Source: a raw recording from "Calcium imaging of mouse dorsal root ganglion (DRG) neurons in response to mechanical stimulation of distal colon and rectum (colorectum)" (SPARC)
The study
The authors record sensory neurons of mouse dorsal root ganglia (DRG), T12 to S1, kept alive ex vivo and still connected to the distal colon and rectum. They stimulate the colorectum mechanically and chemically to characterise the neurons serving it and locate them in the ganglia.

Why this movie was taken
It is one of many recordings across mice, ganglia and stimuli; nobody chose it for what it shows. It films a T12 ganglion of mouse 20200101 (male, 13.5 weeks, saline group). VGLUT2 sensory neurons express GCaMP6f (brighter when calcium rises). The file name suggests graded distension (15 to 60 mmHg), but this is not certain; onset times are not recorded. Only a small share of the neurons serve the colon. Top: widefield fluorescence, reduced in size. Bottom: same field, aligned, each spot's rise over its baseline relative to its surroundings (black none, white 4%), lightly smoothed; whole-field changes are hidden, and focus shifts, movement or debris can light it up. Rings or crescents there when tissue shifts are probably dust. 180 frames, 0 to 21.8 s, one in 10 of 1800 kept, so brief events can be missed. Scale not recorded; the record's frame rate does not fit this file.

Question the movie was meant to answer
Do any neurons in this ganglion change their calcium signal during the recording, and if so, which, when and for how long?

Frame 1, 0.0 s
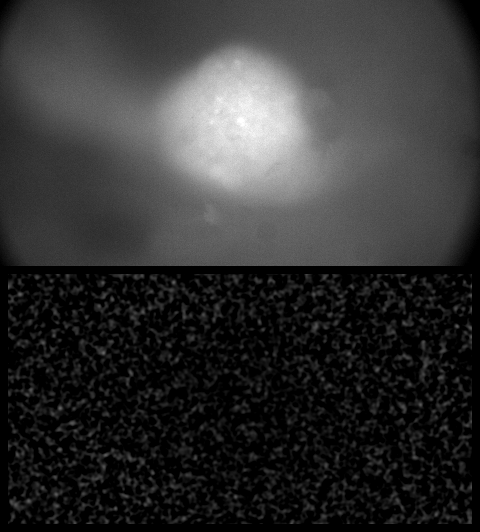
This T12 dorsal root ganglion houses the cell bodies of sensory neurons, each with an axon that splits, one branch running to peripheral tissue and the other to the spinal cord. The paler bands leaving the ganglion on two sides are probably its nerve and root. From other work, the splanchnic nerves carry colorectal signals to thoracolumbar levels, T10 to L1 in mouse [PMC12401814]. Stretch of the gut wall opens mechanically gated channels in their endings, and spikes travel towards the cord and can invade the soma, where voltage-gated channels admit calcium. GCaMP6f binds that calcium and brightens within tens to hundreds of milliseconds, then fades more slowly. In mouse DRG somata it follows single spikes at up to 4 Hz [PMC6513768], so one spike or a very short burst should fade within a few tenths of a second, and only continued firing should hold a soma bright for longer. The experiment asks whether any VGLUT2 neurons here respond, possibly to graded distension; most should not, because they serve skin, muscle or other organs.

At the start the ganglion looks quiet. A few somata near its centre stand out from the diffuse glow of out-of-focus neurons, but this could mean more sensor, higher resting calcium or better focus, not firing. The change map holds only fine grain, inside and outside the ganglion alike, with no soma-sized rise. Whether the stimulus has begun cannot be told.

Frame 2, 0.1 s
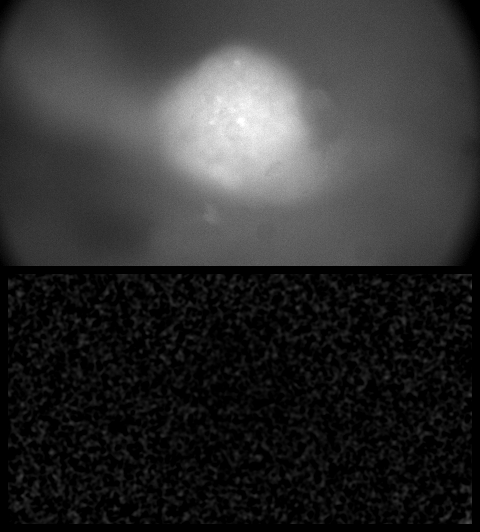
The ganglion stays quiet over this first tenth of a second: no VGLUT2 neuron raises its calcium measurably above its neighbours. The same few central somata stand out as before, and the change map still carries only fine grain, now slightly fainter and no stronger over the ganglion than over the cell-free surroundings, so it reflects camera noise rather than neurons.

The interval limits what this silence means. GCaMP6f needs tens to hundreds of milliseconds to brighten fully, so a neuron that had only just begun to fire could still be hidden, as could a single spike, or a small rise in a deep soma diluted by out-of-focus glow. A sustained burst already under way when recording began might be absorbed into a cell's baseline. The central somata holding steady fits stable sensor content or resting calcium, but two time points cannot separate these.

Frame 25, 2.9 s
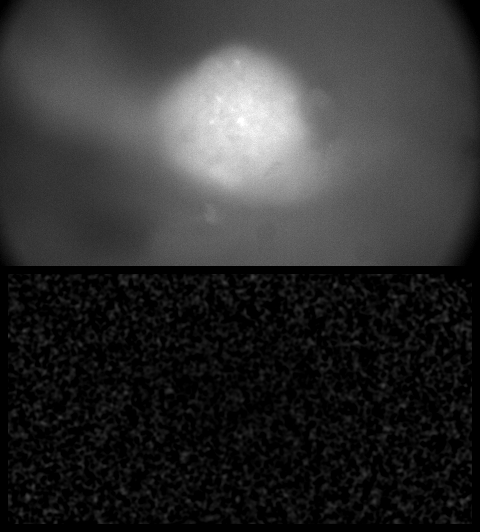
The ganglion stays quiet for nearly three seconds: no VGLUT2 neuron shows a calcium rise that lasts. The brighter central somata hold steady against their neighbours, which strengthens the reading that they simply carry more sensor, rest at higher calcium or sit in better focus.

The only departure is on the ganglion's flank. From about 1.6 to 1.8 s the tissue just inside the border beside the notch dims weakly while a faint glow appears next to it; by 1.9 to 2.0 s this has become a faint streak along the border, nearly gone by 2.1 s. The change runs along the border instead of filling a round soma, and it pairs brightening with dimming, so a small tissue shift or focus change is the likelier cause. Its brevity alone would not exclude a neuron, because GCaMP6f can fade within a few tenths of a second after one or a few spikes.

The silence now covers long enough to argue against sustained firing in any well-focused neuron. Either distension has not begun, or it is too weak for any colon afferents here, or the responders lie too deep to see.

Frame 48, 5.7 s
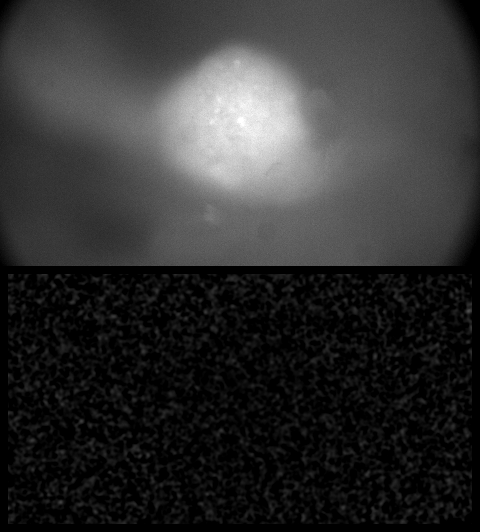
The ganglion remains quiet through 5.7 s: no VGLUT2 neuron shows a soma-sized calcium rise, and the brighter central somata keep their standing against their neighbours. The change map's grain is weakest over the ganglion, as expected where brighter tissue gives proportionally less noise, so a rise of a few percent in a well-focused soma should have shown there. The flank has been still since the streak at 1.9 s; a single event cannot show whether the tissue moves repeatedly or only once.

Nearly six seconds of silence also suggests little spontaneous bursting among the visible neurons. In other work, most intact sensory neurons rarely fire unless their endings are stimulated, so this is probably their resting state. Isolated spikes, deep cells and a slow rise shared by the whole ganglion could still escape notice. Without a stimulus time, the silence cannot yet be called a failure to respond to distension.

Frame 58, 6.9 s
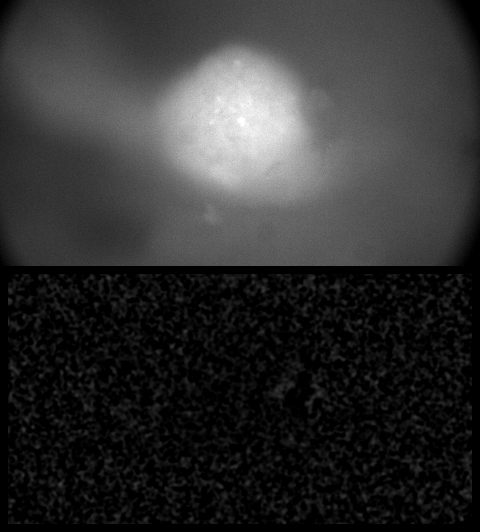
The ganglion seems to be shifting or tilting slightly, not signalling: no VGLUT2 neuron shows a convincing calcium rise of its own. From about 6.6 s a faint change grows on the flank beside the notch, first along the border and then also inside it, ending at 6.9 s as two weak patches on either side of a darker gap. One patch lies just inside the ganglion's edge and the other at or beyond it, where few or no somata are expected. The inner patch is about twice as wide as the somata that can be resolved near the centre, and a firing soma should brighten as one compact spot. A steep border that moves or defocuses instead gains light on some sides and loses it between.

A weak transient in a soma just inside the edge is not excluded; it would keep its place and decay smoothly. The brighter central somata stay steady and equally sharp, so the change is confined to the flank. The movement could be a tug carried from the colon as it distends, but that is a guess, and drift or fluid flow would look the same.

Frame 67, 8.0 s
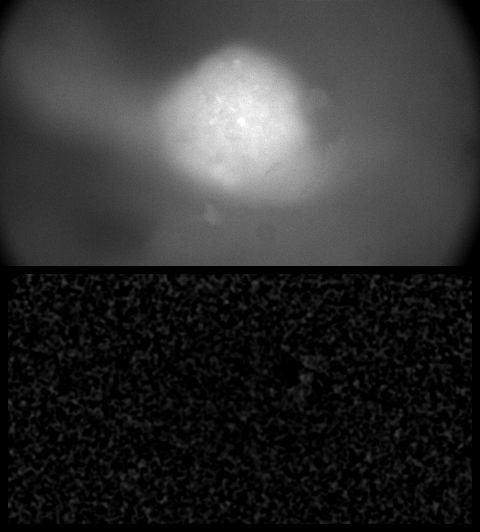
The ganglion's flank seems to be rocking back and forth, while no VGLUT2 neuron shows a calcium rise of its own. The patch just inside the edge beside the notch is strongest at about 7.2 s, about half as strong by 7.4 s and lost by 7.7 s. A faint line along the border follows, and by 8.0 s the pattern has roughly reversed: the border that had been dim is brighter, and the tissue just inside it is dimmer. A border moving or tilting first one way and then the other would produce this swap. Calcium in a firing soma would instead fade in place, so the weak transient left open at 6.9 s is now less likely.

Surface detail elsewhere on the ganglion keeps its sharpness, so this looks like a local movement of the flank and not a change of focus across the whole ganglion. Bath flow or tension carried along the attached nerve could drive it, but neither can be identified here. The brighter central somata remain steady, so there is still no sign of a response to distension.

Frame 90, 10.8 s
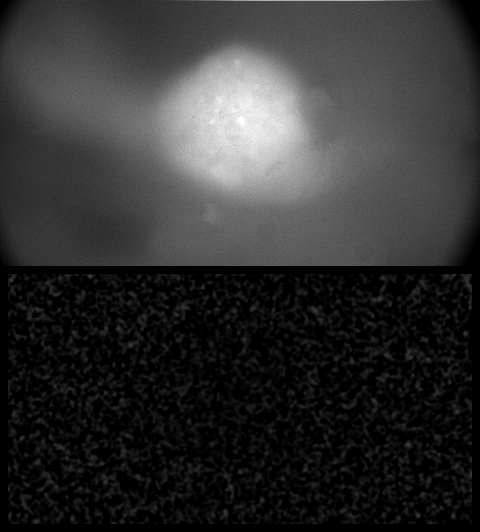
The flank beside the notch completes its swing and then settles, and no VGLUT2 neuron shows a calcium rise of its own. The reversed pattern is strongest at about 8.2 s, when the border is bright and a broad area just inside it is dim, and it is gone by 8.4 s. A streak returns along the border at about 9.1 s. At 9.5 s weak patches flank a darker gap, much as they did at 6.9 s, and from about 9.9 to 10.8 s only grain remains. Bright and dim areas trade places along one edge, which fits a moving or tilting border better than a neuron firing repeatedly, which should light the same round soma each time.

The brighter central somata hold steady through both the movement and the calm. If the tissue movement did come from a pull by the colon, it was not accompanied by a detectable response here. Nearly eleven seconds, half the recording, have now passed without a convincing transient, but the stimulus time is still unknown.

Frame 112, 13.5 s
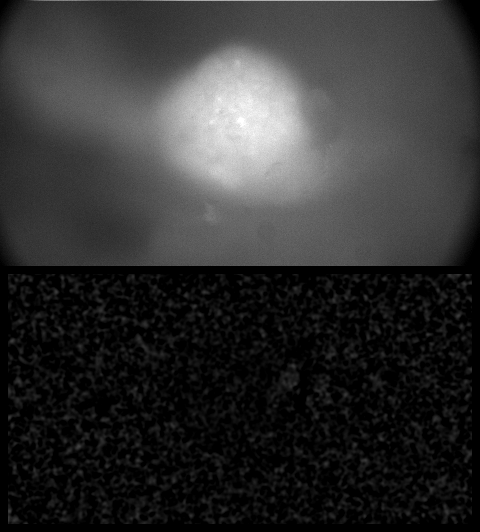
The ganglion stays quiet until about 13.0 s, then its flank beside the notch shifts again; no VGLUT2 neuron shows a convincing calcium rise. A bright streak lights the border at 13.2 to 13.3 s, stronger than any so far, and breaks up by 13.4 s. At 13.5 s a faint patch lies just inside the edge, next to a darker gap along the border with a weaker trace beyond it. This is the order seen from 6.6 to 7.2 s, first the border and then an inner patch beside a gap, repeated about 6.5 s later.

The inner patch is more than twice as wide as the resolved somata near the centre, so it is an unlikely single neuron, though a blurred transient in a deeper cell cannot be dismissed. Its return beside the same dark border favours movement. The brighter central somata remain steady, so there is still no clear response to distension. The repeat after about 6.5 s hints that something regular moves the tissue, perhaps the stimulus, the bath or the gut itself; two rounds are too few to say which.

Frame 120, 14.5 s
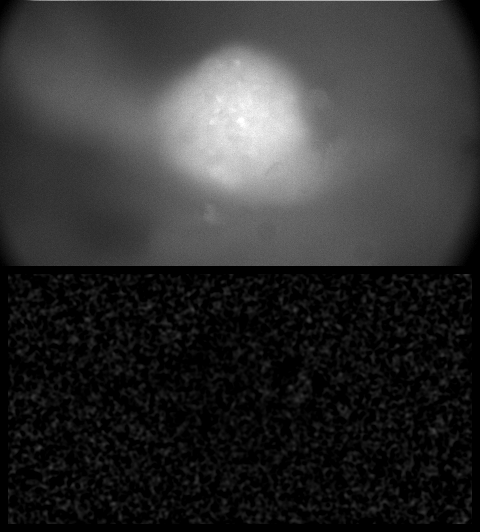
The flank beside the notch rocks again, and the inner patch at 13.5 s now looks much less like a firing neuron. The patch holds at about the same strength to 13.8 s, together with the darker border and the trace beyond it, and all three fade into the grain by about 14.1 s. GCaMP6f could fade this fast after one or a few spikes, so speed does not decide the matter. But a calcium transient would not explain why the dark border and the outer trace come and go with the patch.

A faint streak crosses the border at about 14.3 s, and by 14.5 s the pattern has weakly reversed, with tissue near the former patch dimmer and a faint glow closer to the border. This resembles the swap at 8.0 s, though it is close to noise, and fits an edge moving or tilting back. The brighter central somata hold steady, so no VGLUT2 neuron shows a convincing response to distension, if distension has begun.

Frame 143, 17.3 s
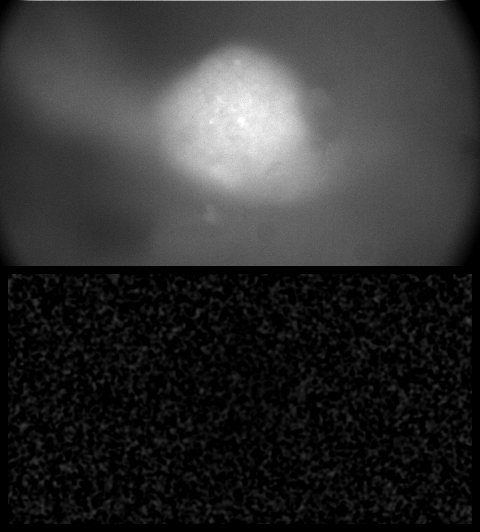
The flank beside the notch makes its strongest swing so far and then settles, while no VGLUT2 neuron shows a calcium rise of its own. At 14.6 to 14.7 s the reversed pattern jumps up, with the border and a wedge just inside it bright and a broad area beside them dim. It closely matches the pattern at 8.2 s, about 6.5 s earlier. The border is then a dark gap at 15.0 s, a thin bright line at 15.5 s and a dark gap again by 15.8 to 16.0 s. By 16.8 to 17.3 s little but grain remains. A round cell would not light as a line or dip below its surroundings 0.3 s later, so an edge moving or tilting to and fro explains this better.

The line resembles the streaks at 1.9 and 9.1 s, so those were probably the same movement. The sequence of streak, inner patch and reversal has now run twice with nearly the same timing, which suggests a regular drive, such as a stepped stimulus or a pump, more than random drift.

The brighter central somata stay steady. If distension is under way, no well-focused neuron here shows a detectable sustained response; weak or deep responders could still be missed.

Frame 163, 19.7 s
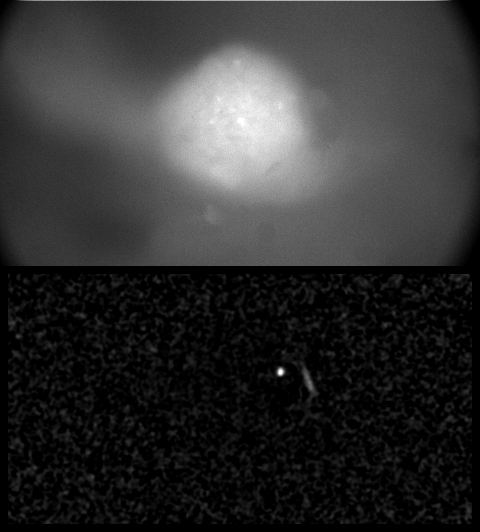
One VGLUT2 neuron now appears to be firing, the first convincing response in this ganglion. Its soma, between the central bright cells and the flank beside the notch, shows nothing above the grain at 18.9 s, is up by about 3% over its surroundings at 19.2 s, stays at 2 to 3% until 19.5 s, then steps up to about 5% at 19.6 to 19.7 s, when it also stands out in the direct fluorescence. A compact spot that brightens in place in steps fits GCaMP6f binding calcium that enters with spikes, first a few and then more.

The flank's border lights as a streak again at 19.6 s, about 6.5 s after the streak at 13.2 s, but the soma was already up 0.4 s earlier, and the same stage of the two previous rounds left this spot unchanged, so movement is an unlikely cause. Drifting debris is less likely too, because the spot does not move.

A lone responder fits the sparse colon supply. If the regular rocking marks pressure steps in the colon, the cell would be responding to a late, stronger step, but that is a guess; spontaneous firing is also possible. The central somata stay steady.

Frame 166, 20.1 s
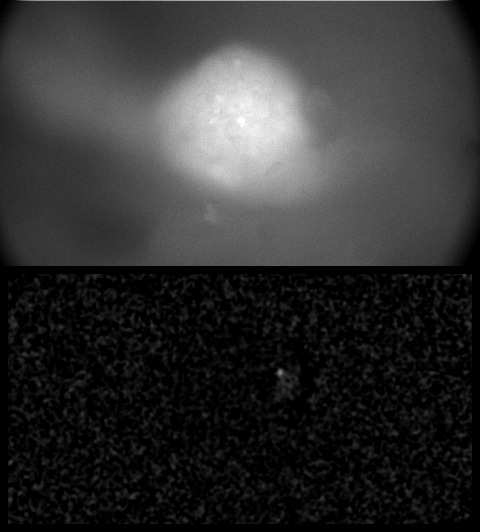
The responding neuron's calcium signal now falls almost as quickly as it rose. Its soma stays near 5% to 19.9 s, drops to about 3% by 20.0 s and to 2% at 20.1 s, still clearly above the grain and without leaving its place. Fading in place fits firing that has stopped or slowed, with calcium being pumped out or buffered and GCaMP6f releasing it, and it makes drifting debris less likely.

The signal loses half its height in about 0.3 s. In other work on mouse DRG, GCaMP6f recovers fast enough to separate single spikes at 4 Hz [PMC6513768], so this speed is ordinary if the clock is right, but the file's uncertain frame rate limits any reading of kinetics. The fall coincides with a flank movement: the border streak vanishes over the same frames and a broad, faint patch appears beside the soma, just inside the edge. That patch is too diffuse for one cell and recalls the earlier rocking. A bright cell nearby keeps its contrast, so defocus probably explains little of the fall. No second neuron joins in.

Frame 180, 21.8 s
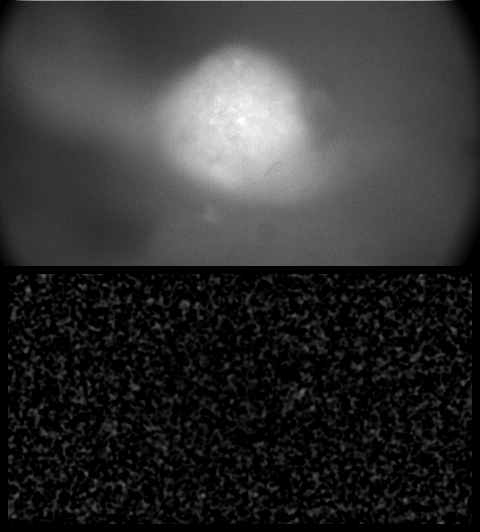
The responding neuron fires again. Its calcium signal sinks to about 1% at 20.2 s, climbs from 20.3 s to a bright, compact peak of about 5% at 20.5 s, falls to half by 20.8 s and is lost by 21.2 s. The return to the same height in the same place fits a second burst that lets in more calcium. Defocus hiding one longer response is less likely, because a bright cell nearby keeps its contrast through the dip, and the same stage of the earlier rocking left this spot unchanged.

The second peak and most of its fall, from 5% to under 2%, take place while the flank is nearly still, which strengthens the case for real firing and real calcium clearance. The flank swings strongly again from 21.1 s, about 6.5 s after the swing at 14.6 s, and may hide the last of the decay, but the soma stays dark when the flank briefly calms at 21.6 s, so its calcium has probably returned near baseline. The stronger grain at 21.8 s spans tissue and surroundings alike, so it is noise.

Over the recording, one neuron responds, from about 19.2 to 21.1 s on this uncertain clock. No second neuron convincingly joins it. Whether distension or spontaneous firing drove it cannot be told without a stimulus time.

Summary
Dorsal root ganglion neurons carry signals from the body to the spinal cord. In those serving the colon, wall stretch opens mechanically gated channels in the endings, and spikes can invade the soma, where calcium enters and brightens GCaMP6f. This is known from other work; the movie shows only the somata.

For about 19 s no VGLUT2 neuron in this T12 ganglion showed a convincing calcium rise. A few central somata stayed brighter than their neighbours throughout, probably through more sensor, higher resting calcium or better focus. The flank beside the notch changed repeatedly (faintly at 1.6 to 2.0, then 6.6 to 9.5, 13.2 to 16.0 and 19.6 to 21.7 s), as streaks, patches and reversals in nearly the same order about every 6.5 s, which fits tissue being moved or tilted by something regular.

One soma between the central cells and that flank rose by about 3% at 19.2 s and 5% at 19.6 to 19.9 s, sank to about 1% at 20.2 s, peaked again at 5% at 20.5 s and was lost by 21.2 s. It probably fired two bursts.

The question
The movie answers partly. One neuron probably changed its calcium signal, by about 5% over its surroundings, for nearly 2 s (19.2 to 21.1 s) with a dip near 20.2 s. The frames at 19.2, 19.7 and 20.5 s show it best; 18.9 and 21.2 s bound it. The 20.5 s frame matters most, because the soma shone while the flank was nearly still. A bright cell nearby kept its contrast through the dip, so movement explains little of it.

No second neuron convincingly responded, but weak, deep, very brief or ganglion-wide changes could be missed. The duration depends on an uncertain clock, and without stimulus times the response cannot be tied to distension or called spontaneous.

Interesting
1. The responding neuron's signal peaked twice, and its first rise came in two steps. Separate bursts are the likelier reading; one longer response hidden briefly by defocus is less likely, because neither the nearby bright cell nor the soma in earlier rounds of rocking showed such a dip. All the unsampled frames would help; repeated trials with nerve recording would test it directly.

2. The neuron's signal lost half its height in about 0.3 s after each peak. This is plausible for GCaMP6f in DRG somata, which can separate spikes at 4 Hz [PMC6513768]. If the true clock is slower than the labels, the firing tapered off instead of stopping. Camera timestamps and a single nerve shock, giving a known response, would separate these.

3. The flank rocked about every 6.5 s, and the neuron fired with the last round. Recordings of the same ganglion during mucosal shear lack this rhythm, and two distension recordings from other mice also show tissue movement in evenly spaced rounds. Similar experiments used distension steps of 15 to 60 mmHg [PMC6513768], so each round may be one pressure step tugging the ganglion through its nerve, which would make this a high-threshold neuron. This is a guess: earlier rounds lit no neuron, and the soma rose about 0.4 s before the flank visibly moved. A recorded pressure trace, with the nerve pinned to stop the tug, would test it.

